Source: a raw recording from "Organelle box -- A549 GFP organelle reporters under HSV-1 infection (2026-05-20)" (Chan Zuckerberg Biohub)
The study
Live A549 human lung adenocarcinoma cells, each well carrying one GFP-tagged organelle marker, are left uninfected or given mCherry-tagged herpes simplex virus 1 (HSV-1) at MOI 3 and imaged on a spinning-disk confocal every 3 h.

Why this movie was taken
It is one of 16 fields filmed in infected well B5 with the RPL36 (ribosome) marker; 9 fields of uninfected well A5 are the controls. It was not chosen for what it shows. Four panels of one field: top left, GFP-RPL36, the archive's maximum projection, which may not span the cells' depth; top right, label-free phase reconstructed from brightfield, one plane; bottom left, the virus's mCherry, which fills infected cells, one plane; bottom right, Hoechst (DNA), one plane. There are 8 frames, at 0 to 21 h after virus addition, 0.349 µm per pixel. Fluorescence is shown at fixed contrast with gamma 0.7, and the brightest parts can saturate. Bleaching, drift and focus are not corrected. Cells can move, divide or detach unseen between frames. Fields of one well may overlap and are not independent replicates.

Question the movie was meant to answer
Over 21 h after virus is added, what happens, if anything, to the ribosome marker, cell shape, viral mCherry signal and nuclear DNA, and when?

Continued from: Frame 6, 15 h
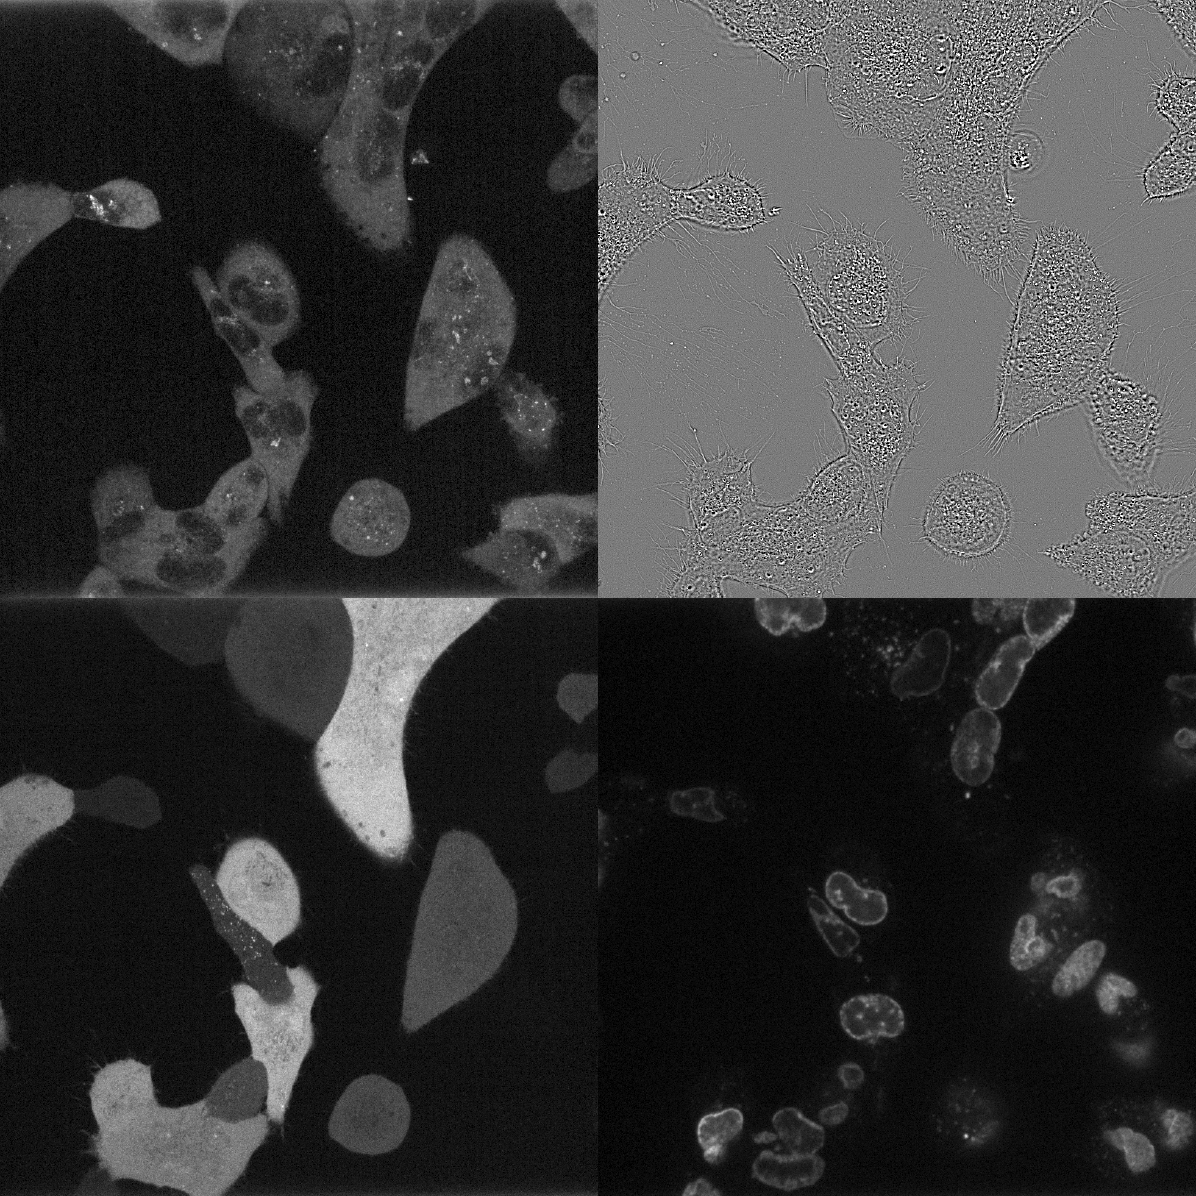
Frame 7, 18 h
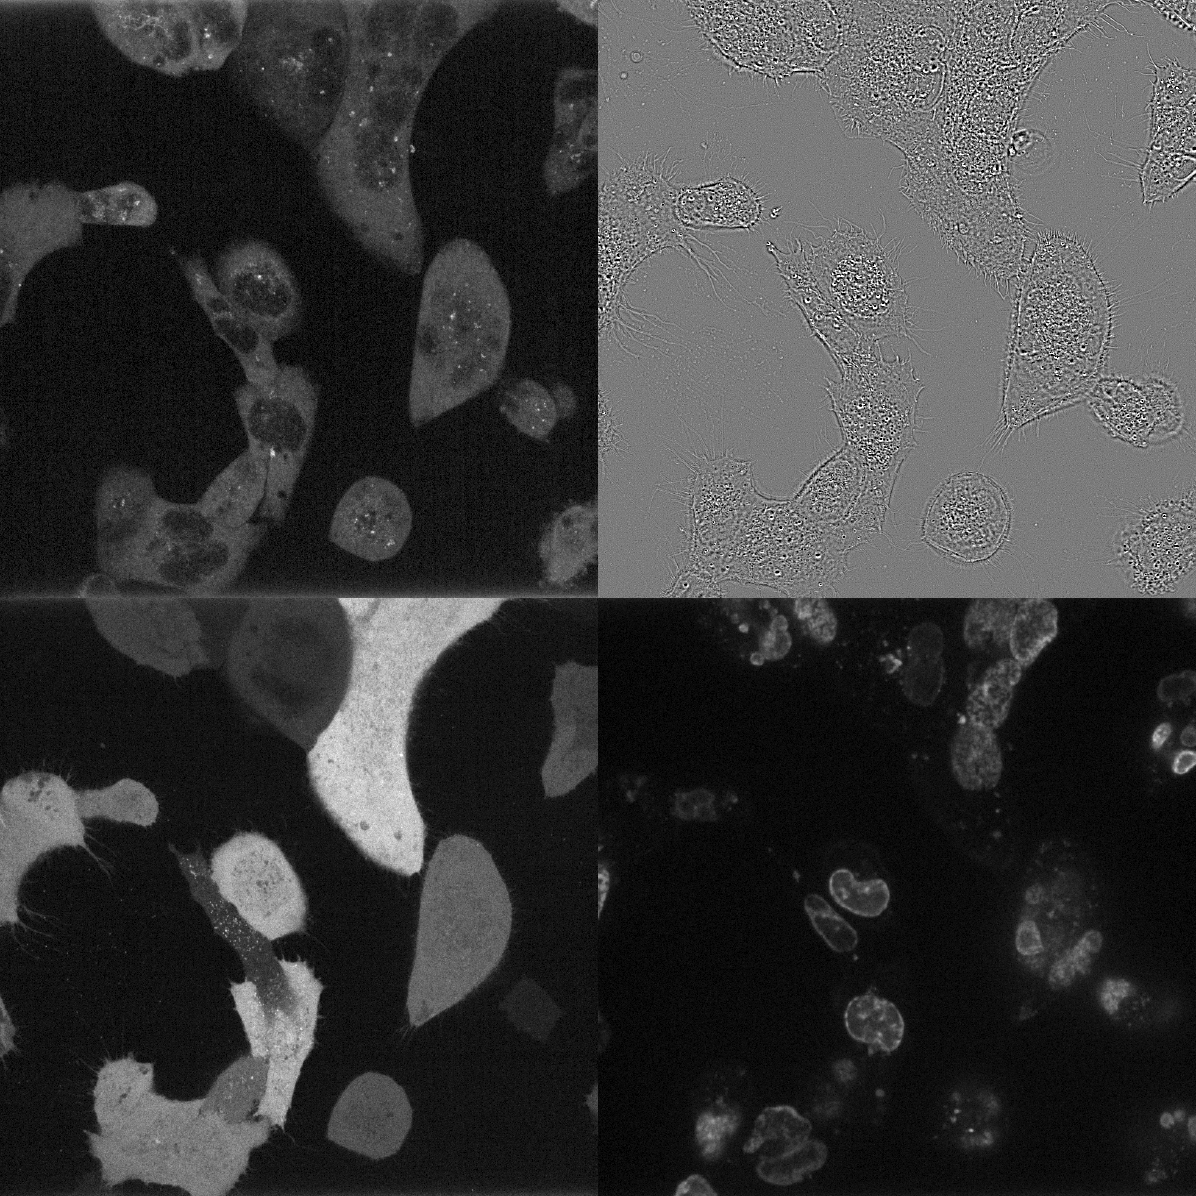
Infection is still advancing cell by cell, as reporter-poor cells switch on viral genes. The small cell left of the gap has gained much mCherry, and its RPL36 nucleoli have dimmed into a few clumps. Its mCherry and RPL36 both still step sharply at the neck with the neighbour, so its own expression explains the rise better than full fusion, though a small opening is possible. At the right edge, two reporter-positive cells have spread into contact, but their mCherry levels still differ across an internal step, which fits overlap better than fusion. The narrow cell's mCherry boundary with the spindle cell has blurred at one end, suggesting either overlap or early mixing.

Below the right-hand syncytium, a cell that was already blebbed at 15 h, before its reporter showed, is now more compact and weakly mCherry-positive, with a dim cell pressed against it; shape loss again came before detectable reporter. The spread, reporter-negative cells at lower right, which had kept bright nucleoli, are gone from their place, so they have rounded, moved or detached.

The oval and spindle nuclei keep Hoechst rims, but those in the long syncytium look mottled and less hollow. This could reflect late chromatin reorganisation, or a change in nuclear height relative to the single plane. Small, bright nuclear pieces at the right edge suggest some dying cells.

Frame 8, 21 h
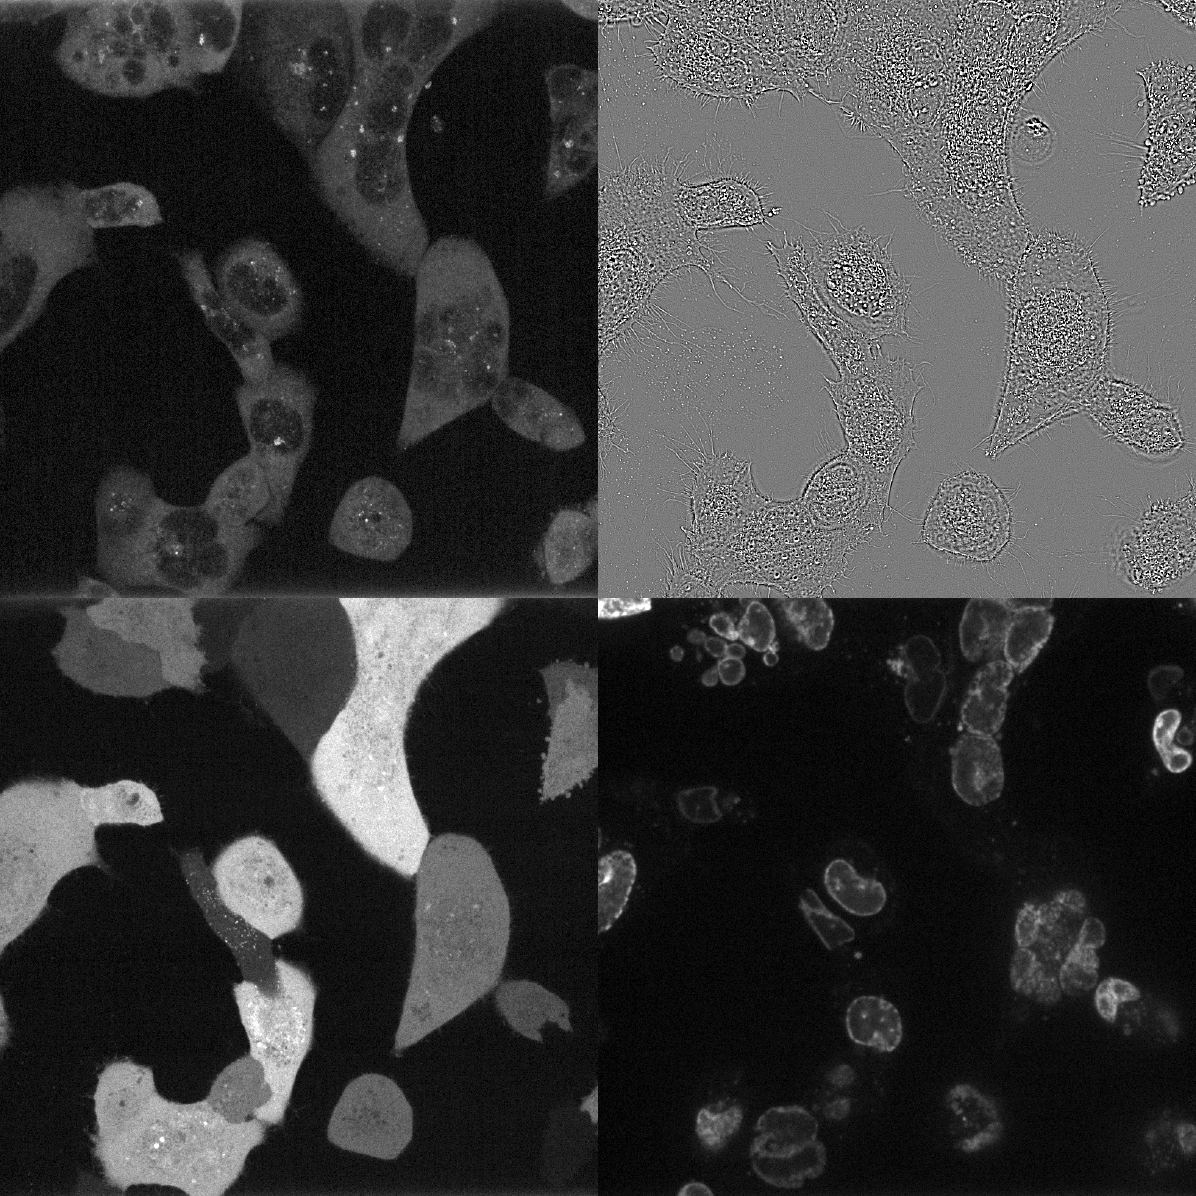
Infection is now deepening inside cells that are already infected, more than spreading by fusion. The small cell left of the gap now has more mCherry than its larger neighbour, with a sharp step at its neck. Mixing alone could not raise it above that neighbour, so its own viral expression must contribute. The narrow cell's border with the spindle cell is crisp again, so the 18 h blurring was probably overlap. The long syncytium now touches the right-hand one without their mCherry levels evening out, and the overlapping cells at the right edge still differ across a sharp step.

The long syncytium's nuclei again have Hoechst rims, with hollow interiors in the upper ones, so their mottling at 18 h was probably a focus effect. The right-hand syncytium's nuclei form a central cluster, perhaps gathered by the cytoskeleton, though they are also in better focus. At the top edge, an infected cell or overlapping pair holds a cluster of small, separately rimmed nuclei, suggesting nuclear fragmentation or several merged micronucleated cells.

RPL36 leaves most infected nuclei dark with only a few clumps, while the cytoplasmic pool persists, fitting failed assembly but durable ribosomes. The reporter-positive cell below the right-hand syncytium has enlarged from about 300 to 390 µm² as its mCherry rose, so its compaction was partly reversible. Bright mCherry puncta in the spindle cell may be reporter aggregates or degradative compartments.

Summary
A549 cells assemble ribosomal subunits in nucleoli and export them to the cytoplasm; HSV-1 depends on those ribosomes while remodelling the nucleus. At 0–3 h, RPL36 filled nucleoli and cytoplasm, viral mCherry was at background, and one mitotic cell had probably divided. By 6 h, many cells had contracted and the first cell was faintly reporter-positive. At 9 h, mCherry had risen in more cells, and Hoechst was shifting to the rims of some positive nuclei, probably as replication compartments expanded, as in other cell types (PMC6832731). By 12 h, infected neighbours had probably fused above the gap and in the right-hand cluster, which was one smooth, multinucleate body by 15 h. RPL36-labelled nucleoli shrank or faded in most infected cells from 9 to 15 h, while the cytoplasmic pool dimmed only gradually, consistent with failing subunit assembly but durable ribosomes. Other nucleolar proteins are known to leave nucleoli during HSV-1 infection (PMC3019417). From 18 to 21 h, late cells raised their own reporter. Cells were lost from the field, though whether they died or moved away is unknown, and most remaining ones were still attached.

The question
MCherry appears at 6 h, rises clearly at 9–12 h and keeps rising in many cells to 21 h, unevenly between cells. Cells contract by 6 h, often before detectable mCherry, and probable syncytia appear at 12–15 h. Cell cover falls from about 65% of the field to 35%, whereas two uninfected fields grow from 60–70% to about 90% with ongoing mitoses, so the contraction and loss are not explained by imaging alone. Hoechst rims begin at 9 h and are clear at 12–21 h, though not in every nucleus; control nuclei stay filled. RPL36-labelled nucleoli are compact and bright at 6 h, then fade, most clearly by 15 h, while control nucleoli stay bright to 21 h, so bleaching does not explain the loss. Cytoplasmic RPL36 falls by about 30%, against about 10% or less in controls. Two other fields of the infected well contract and lose nucleolar signal too, but they do not clearly share the 6 h brightening. Timing is coarse at 3 h intervals, the controls are a different well, and projected RPL36 and single-plane Hoechst depend on cell height.

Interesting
1. Fusion seems selective. Right-hand cells merged by 12–15 h, yet the narrow cell's mCherry stayed far below that of brighter neighbours through 21 h, and touching cells at the right edge kept different levels. Glycoprotein display or contact type may set who fuses. I am fairly confident of the borders, less of the cause. Photobleach one partner, and stain surface gB and gD.

2. Some rounding reverses. A lower-left cell, rounded at 12 h, had flattened by 15 h; a reporter-positive cell below the right-hand syncytium, compact at 18 h, had enlarged by roughly a quarter at 21 h. Adhesion may loosen transiently as infection starts. Low to moderate confidence, because neighbouring cells overlap them. Image actin and paxillin every few minutes, with and without ROCK inhibitor.

3. Reporter level does not predict nuclear change. The weakly positive narrow cell showed a Hoechst rim by 12 h and had lost its bright nucleoli by 15 h, while nuclei in the right-hand syncytium stayed more filled. Viral genome dose, nuclear age after fusion or focus could explain this. Moderate confidence. Label ICP8 and nascent rRNA in z-stacks.

